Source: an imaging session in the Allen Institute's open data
# Somatostatin cells favour two familiar images, mostly when the mouse is moving

For the first fifty seconds of its task, this mouse saw only pictures it had never seen before. After a brief opening burst, many of the somatostatin interneurons in its visual cortex hardly answered. Then a picture from its training appeared. Within two flashes, cells in three visual areas were responding strongly.

The day's image set held six novel pictures and two familiar ones, so the same inhibitory cells could be watched meeting both kinds, seconds apart. Overall the familiar images drove them twice as hard. The surprise is how conditional that preference was. It was small while the mouse sat still and large when it shuffled forward at a few centimetres per second. It grew as an image repeated. It was clear in only two of the four areas. And it began to narrow within minutes, as the responses to the novel images doubled and those to the familiar ones fell.

## The cells and the experiment

Somatostatin (Sst) cells are one of the main classes of cortical inhibitory neuron. Other work has shown that in the upper layers they pool input from nearby pyramidal cells and inhibit pyramidal dendrites. They are in turn inhibited by VIP interneurons, and they inhibit VIP cells back. Their activity therefore helps set how much influence dendritic input has on the cortex's output.

The mouse, a five-month-old male, was head-fixed on a wheel. A natural image flashed for 250 ms every 750 ms, and the mouse earned water by licking when the image changed. Each unbroken series of one image typically lasted about ten seconds, and about one flash in twenty-five was omitted. The hour-long task was flanked by five minutes of grey screen and followed by ten showings of a 30-second film. The mouse caught 88 of 94 changes in the first 38 minutes, though with many premature licks. It then largely stopped working and caught 7 of 125.

The calcium indicator GCaMP6f reported the activity of 70 Sst cells, at depths of about 175 and 275 µm. There were 23 in primary visual cortex (V1), 10 in the lateromedial area (LM), 20 in the anterolateral area (AL) and 17 in the anteromedial area (AM). Ten V1 cells appeared at both depths and are counted once.

A "response" below is the rise in fluorescence after a flash, beyond what follows an omitted flash, as a percentage of resting fluorescence. Of the 70 cells, 68 were reliably excited by at least one image. A typical response was half risen at 0.14 s and peaked at 0.29 s.

## Familiar images recruit more Sst activity, but not everywhere

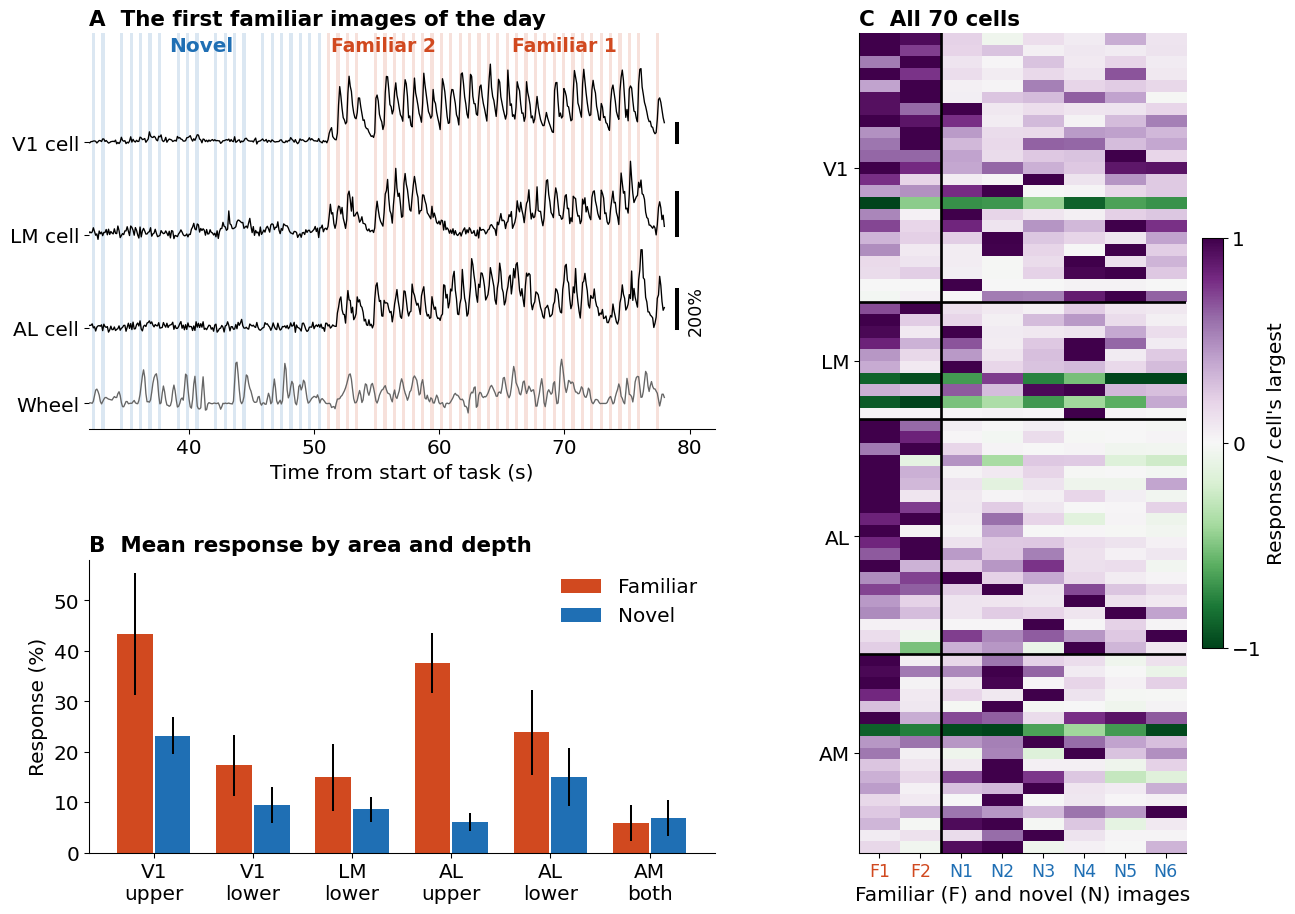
*A: three cells chosen for their strong preference; stripes are flashes. B: means and standard errors across cells. C: one row per cell; green means suppression.*

The mean response was 23% to familiar images and 11% to novel ones. Five strongly driven cells supplied about half of that difference, and the median responses were 16% and 10%. The two familiar images ranked first and second of the eight, at 27% and 18%, while the novel ones ranged from 8% to 14%. Thirty cells reliably preferred the familiar pair and 19 preferred the novel set. Sixteen cells had the two familiar images as their top two, where random rankings would give two or three cells.

The areas differed sharply. Familiar images were 1.9 times as effective as novel ones in V1 and 3.1 times in AL. In upper AL the ratio was about six, and 10 of 11 cells preferred the familiar images. LM was mixed: its ratio was 1.7, but only two of its ten cells preferred the familiar images and five preferred the novel ones. In AM the ratio was 0.85, and only 2 of 17 cells preferred the familiar images.

The direction of the effect agrees with earlier work. Sst cells in layer 4 of V1 grow more active as a grating becomes familiar over days (Hayden and colleagues, 2021). In the present task, VIP cells are driven by novel images and suppressed by familiar ones (Garrett and colleagues, 2020). Mutual inhibition between the two classes is thus a plausible mechanism, with novelty tipping the balance towards VIP cells.

Two pictures are a thin basis, however. Any given pair would top the ranking by luck one time in 28. The stronger familiar image also made the pupil swing by about 5% with each flash, against less than 2% for every other image, so it may simply be a more potent stimulus. And each area was sampled at one site, so differences between areas could reflect which part of the picture each site saw.

## A slow shuffle nearly triples the familiar response

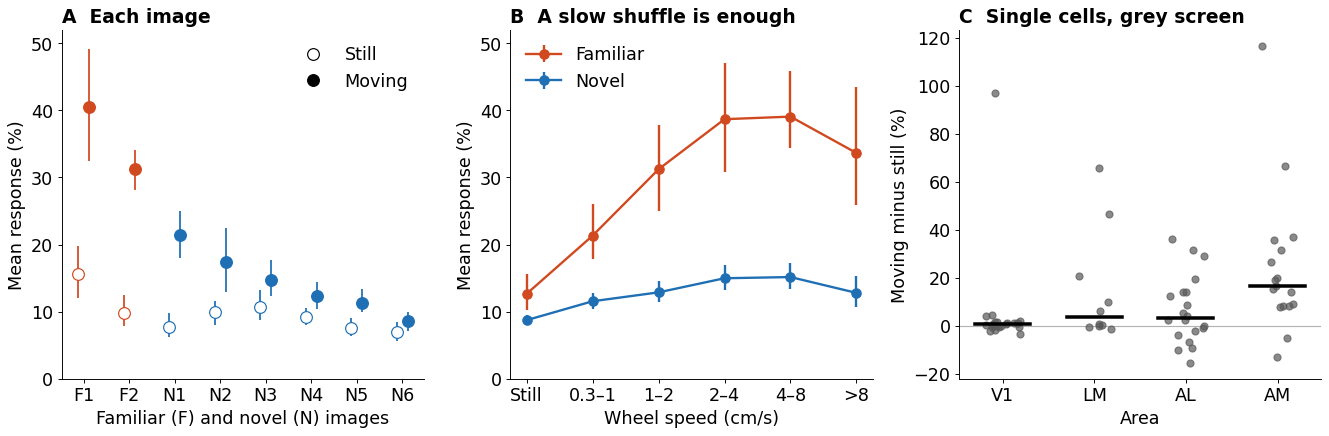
*A and B: population means from the third flash of a series onward, with 95% intervals. C: each dot is a cell, and bars are medians.*

This mouse rarely ran fast during the task. It alternated between sitting still and short forward steps, with a median speed of about 3 cm/s when moving. Those steps had a large effect. Responses to repeated familiar images rose from 13% to 37%, a factor of 2.9 (95% interval 2.4 to 3.4). Responses to novel images rose from 9% to 14%, a factor of 1.6 (1.5 to 1.8). The effect was complete at 2–4 cm/s, and faster running added nothing.

The familiar images therefore led by a factor of 1.5 in the still mouse and 2.6 in the moving mouse, or 1.3 and 2.1 after the first eight minutes. During stillness the weaker familiar image was indistinguishable from the novel ones.

Movement reliably increased the flash responses of 57 cells and reduced those of three. Its size depended on the image even within one cell. Thirty-six cells had a good response to both a familiar and a novel image, of similar average size. In them, movement multiplied the familiar response by a median of 2.6 and the novel response by 1.3. There was one clear exception among the images: the novel picture that opened the session was amplified 2.8-fold, like a familiar one.

The pattern held without licking, at similar pupil sizes, at similar gaze positions and when the brain was steady under the microscope. It was much stronger in the cell bodies than in the surrounding tissue. It also outlasted the mouse's interest in the task. Familiar responses during movement were 37% while the mouse worked and 35% after it quit. Arousal seemed to contribute something by itself, since in the still mouse familiar responses rose from 9% with the smallest pupils to 16% with the largest.

On the grey screen, movement separated the areas. It raised fluorescence by more than 10% in only 1 of 23 V1 cells, but in 3 of 10 LM cells, 7 of 20 AL cells and 11 of 17 AM cells. In V1, then, movement amplified visual input and did almost nothing alone. In AM it was enough to activate the cells.

The amplification in V1 fits reports that locomotion excites Sst cells during visual stimulation but hardly in darkness (Pakan and colleagues, 2016), and especially with large stimuli (Dipoppa and colleagues, 2018). The lack of an effect on the grey screen is unexpected, because Dipoppa and colleagues found that locomotion excited most V1 Sst cells there too.

A plausible explanation for the dependence on familiarity is that movement increases both the excitation of Sst cells and the activity of VIP cells. If a novel image also drives the VIP cells, their inhibition cancels much of the extra excitation. A familiar image would let it through. VIP cells were not recorded, so this is a guess.

## The preference grows as an image repeats

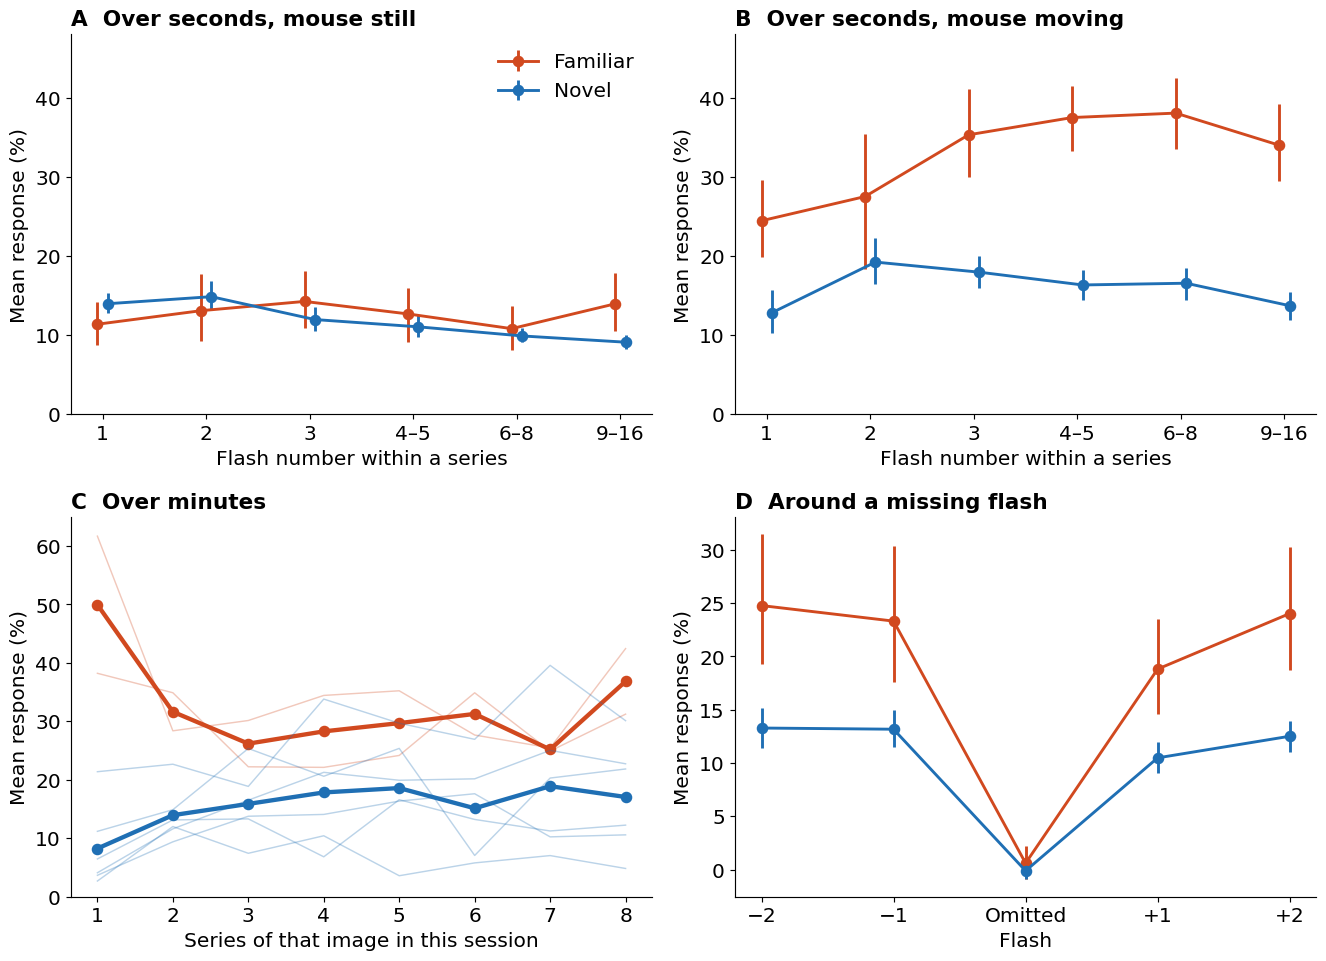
*A, B and D: population means with 95% intervals. C: the first ten flashes of each series; thin lines are single images.*

Averaged over the session, familiar and novel images gave nearly the same response on the first flash after a change, 16% and 14%. By flashes 9 to 16 they gave 25% and 11%. All six novel images faded over a series, and neither familiar image did over the session as a whole.

The even start owes much to behaviour. The mouse was still at about seven changes in ten, and while working it began stepping as it drank. In the still mouse, the first flash slightly favoured the novel images, 14% against 11% (panel A). In the moving mouse the familiar images already led on the first flash, by 24% to 13%, although only 12 familiar series began this way (panel B). Upper AL showed the preference on the first flash even with both states pooled, at 26% against 10%.

Repetition then shifted the balance towards the familiar images in both states. In the still mouse, novel responses lost 36% of their size between the first two flashes and flashes 9 to 16, while familiar responses did not reliably change. In the moving mouse, the familiar response climbed to 35% by the third flash, 1.5 s after the first, and stayed near that level.

Hayden and colleagues found that Sst responses to familiar and novel gratings took several seconds to separate. Here, in the moving mouse, part of the preference arrived within half a second. Its later growth might come from adaptation of the inputs that carry novel images, or from recurrent activity that builds up for familiar ones.

## Responses to novel images double within minutes

The very first encounter with a novel image was usually ineffective (panel C). Its first ten flashes evoked 8% on average. The exception was the picture that opened the task, which evoked 21% before fading. The second series of the same image evoked 14% on average, and the third to sixth evoked 17%. All six images showed the increase, as did 57 of 70 cells and all four areas. Most of it was complete by the third series, 8 to 12 minutes into the task, after only about 50 to 140 flashes of each picture.

This does not look like a general warming up. Over the same encounters the familiar responses fell to 29%, from 50% in one exceptional stretch about a minute into the task. The doubling also remained after allowing for movement, pupil size and licking. Together, the rise and the fall shrank the lead of the familiar images from about sixfold at first meeting to less than twofold.

So repetition had opposite effects on two time scales. Over seconds it weakened the response to a novel image, and across encounters minutes apart it strengthened it. The gap never closed, however. Novel responses levelled off. They slipped to 11% late in the hour, but mostly because the mouse moved less; during movement they were still 15%.

One guess is that two processes are at work. A fast one might remove the extra suppression that comes with something never seen before, perhaps as VIP responses habituate. A slow one, needing days, might strengthen the excitation that trained images deliver. Because all first encounters fell in the first six minutes, this session cannot fully separate learning each picture from getting used to novelty in general.

## Recent activity may prime the next response

An adapting neuron should respond more strongly after a rest. These cells appeared to do the opposite (panel D). After an omitted flash, the next response was about a fifth smaller than the one before the gap, 13% against 16%, and it had recovered one flash later. The dip occurred for both kinds of image, in both the still and the moving mouse.

There were weaker signs that activity carried over from one picture to the next. The first flash of a novel image evoked 17% if it followed a familiar image and 13% if it followed another novel one. The extra response lasted about two flashes and came mainly from the cells that favoured the familiar images. More generally, 60 of 70 cells tended to answer a new picture more strongly when the preceding picture was one that drove them well.

The cells may thus keep a trace of their own recent drive for a second or two. Excitatory synapses onto Sst cells are known to facilitate strongly, including in the living mouse (Pala and Petersen, 2015), although that was measured over much shorter intervals. Facilitation is a reasonable candidate here, but this is the least secure finding. Both effects depend on allowing for the fading glow of the previous response. Leftover calcium can also make the indicator more sensitive, which could account for about half of the dip.

## Single cells are selective and respond in streaks

Sst cells are often pictured as a blanket of inhibition that averages local activity. Here they were choosy. Among the 63 cells with a best response above 10%, 44 responded at more than half their maximum to only one or two of the eight images. One V1 cell and one LM cell responded at least 35 times more to one novel picture than to any other. Preferences were stable, with a median correlation of 0.97 between alternate series.

On an average flash, 15% of cells gave a response clearly above noise. The figure ranged from 10% for novel images in the still mouse to 36% for familiar images in the moving mouse. A typical cell responded detectably to only half the flashes of its best image, with a median size of 74% when it did. Successes came in streaks: the chance of a response was 0.74 after a response and 0.26 after a failure. The strongest tenth of flashes supplied about half of a cell's total response.

Despite this patchiness, the pattern across the 70 cells identified the picture on 95% of single flashes in held-out series, where chance is 12.5%. Accuracy was almost the same during stillness and movement, 94% and 96%. Movement changed the amount of Sst activity far more than its specificity.

Selective input from pyramidal cells, sharpened by a threshold, could produce this behaviour. The streaks were still evident four flashes later, so they probably reflect slow changes of state more than brief priming. Calcium imaging misses weak firing, so the cells' spiking is likely to be less sparse than these numbers suggest.

## A film drives most cells harder still, and exposes a minority

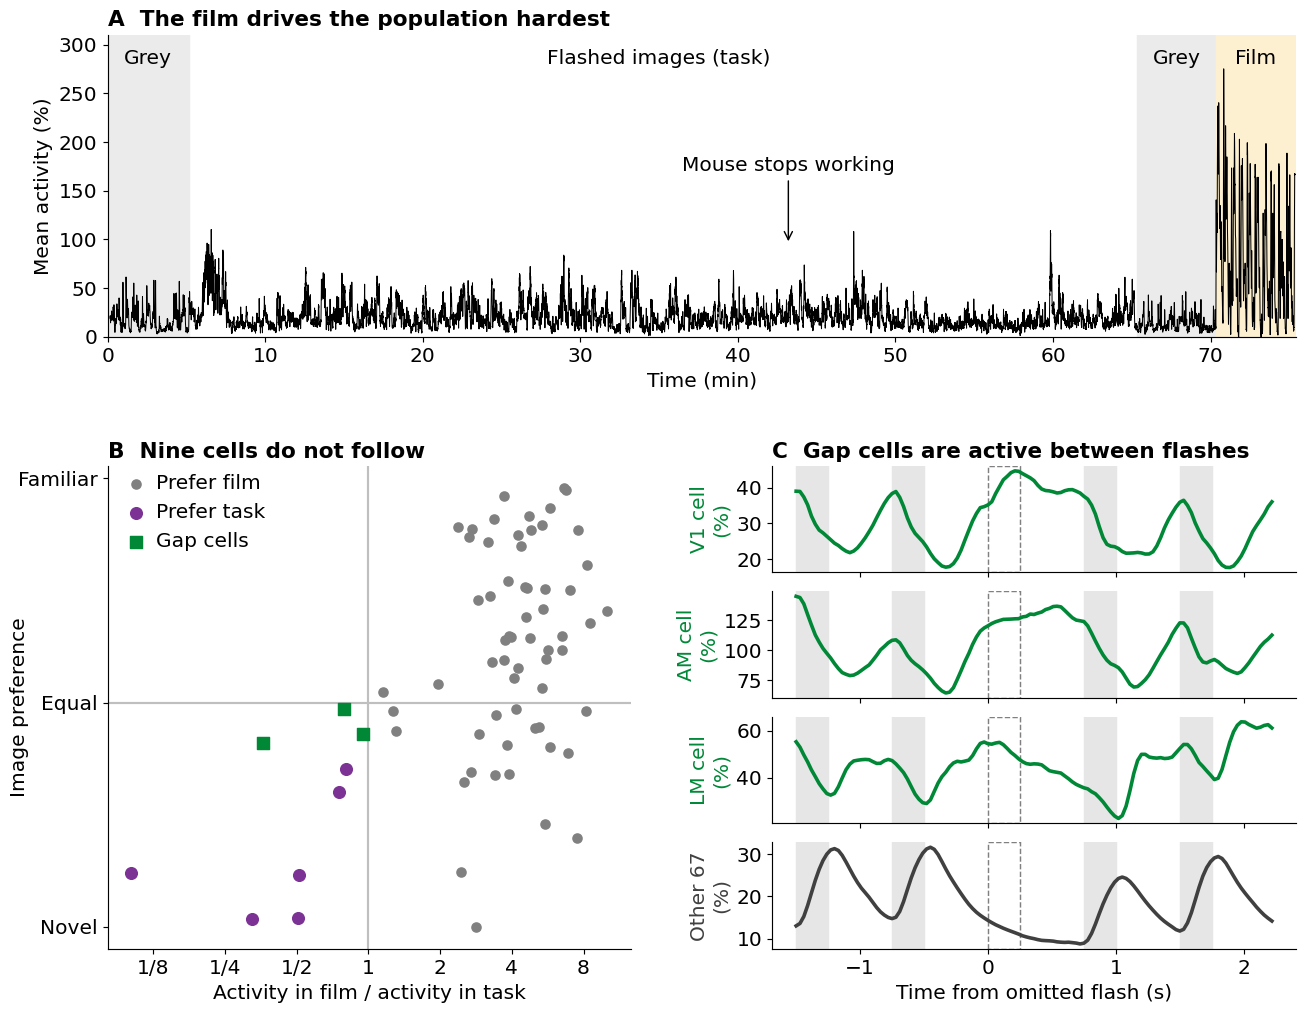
*Activity is fluorescence above rest. A: mean of all cells. B: one point per cell. C: each row has its own scale; grey bars are flashes, and the dashed box is the omitted one.*

The task used only a small part of the cells' range. Mean activity was 24% during the task and 81% during the film. The mouse ran for two thirds of the film, but the difference remained when it was still (17% and 63%). The film was on screen continuously, which explains some of this. But its best moment lifted the population to about 200%, three times the average peak for familiar flashes during movement. The response roughly halved over the ten showings, so repetition does not always strengthen Sst activity. Sustained, wide-field motion may suit cells that sum their input over space and time.

Nine cells, spread over all four areas, were no more active in the film than in the task. None of them preferred the familiar images. Five were excited by flashes and reliably preferred the novel ones, and the other four were suppressed by most images. The nine also included the five cells most strongly activated by movement on the grey screen.

Three of the suppressed cells, one each in V1, LM and AM, worked in opposite phase to the rest. Flashes pushed them down, and they recovered in the gap. The V1 and AM cells peaked just as the next image arrived. When a flash was omitted they stayed active until the following one, while the rest of the population fell quiet. This need not be a prediction signal, since release from flash-driven inhibition would produce it. The LM cell instead rebounded as soon as an image went off, and lost about a third of its activity during an omission, as a response to image offset would.

The V1 and AM gap cells resemble VIP cells more than they resemble their neighbours. They may belong to a distinct Sst subtype, or be other interneurons labelled by the same genetic line. Their identity cannot be read from activity alone.

## What this suggests about the circuit

In this one mouse, Sst activity depended jointly on which picture was shown, how long it had been repeating, whether the animal was moving and, apparently, how well the animal knew the picture. During the task it was greatest for a known image, repeated, in a moving animal. It was usually weak at the first meeting with a new image, even though the mouse was moving then too.

If Sst activity translates into dendritic inhibition, the circuit would damp well-known input during active behaviour and leave dendrites comparatively open during the first minutes with something new, when plasticity is most useful. That function is a conjecture. Testing it would need the familiar and novel pictures to swap roles between mice, with VIP and pyramidal cells recorded alongside.

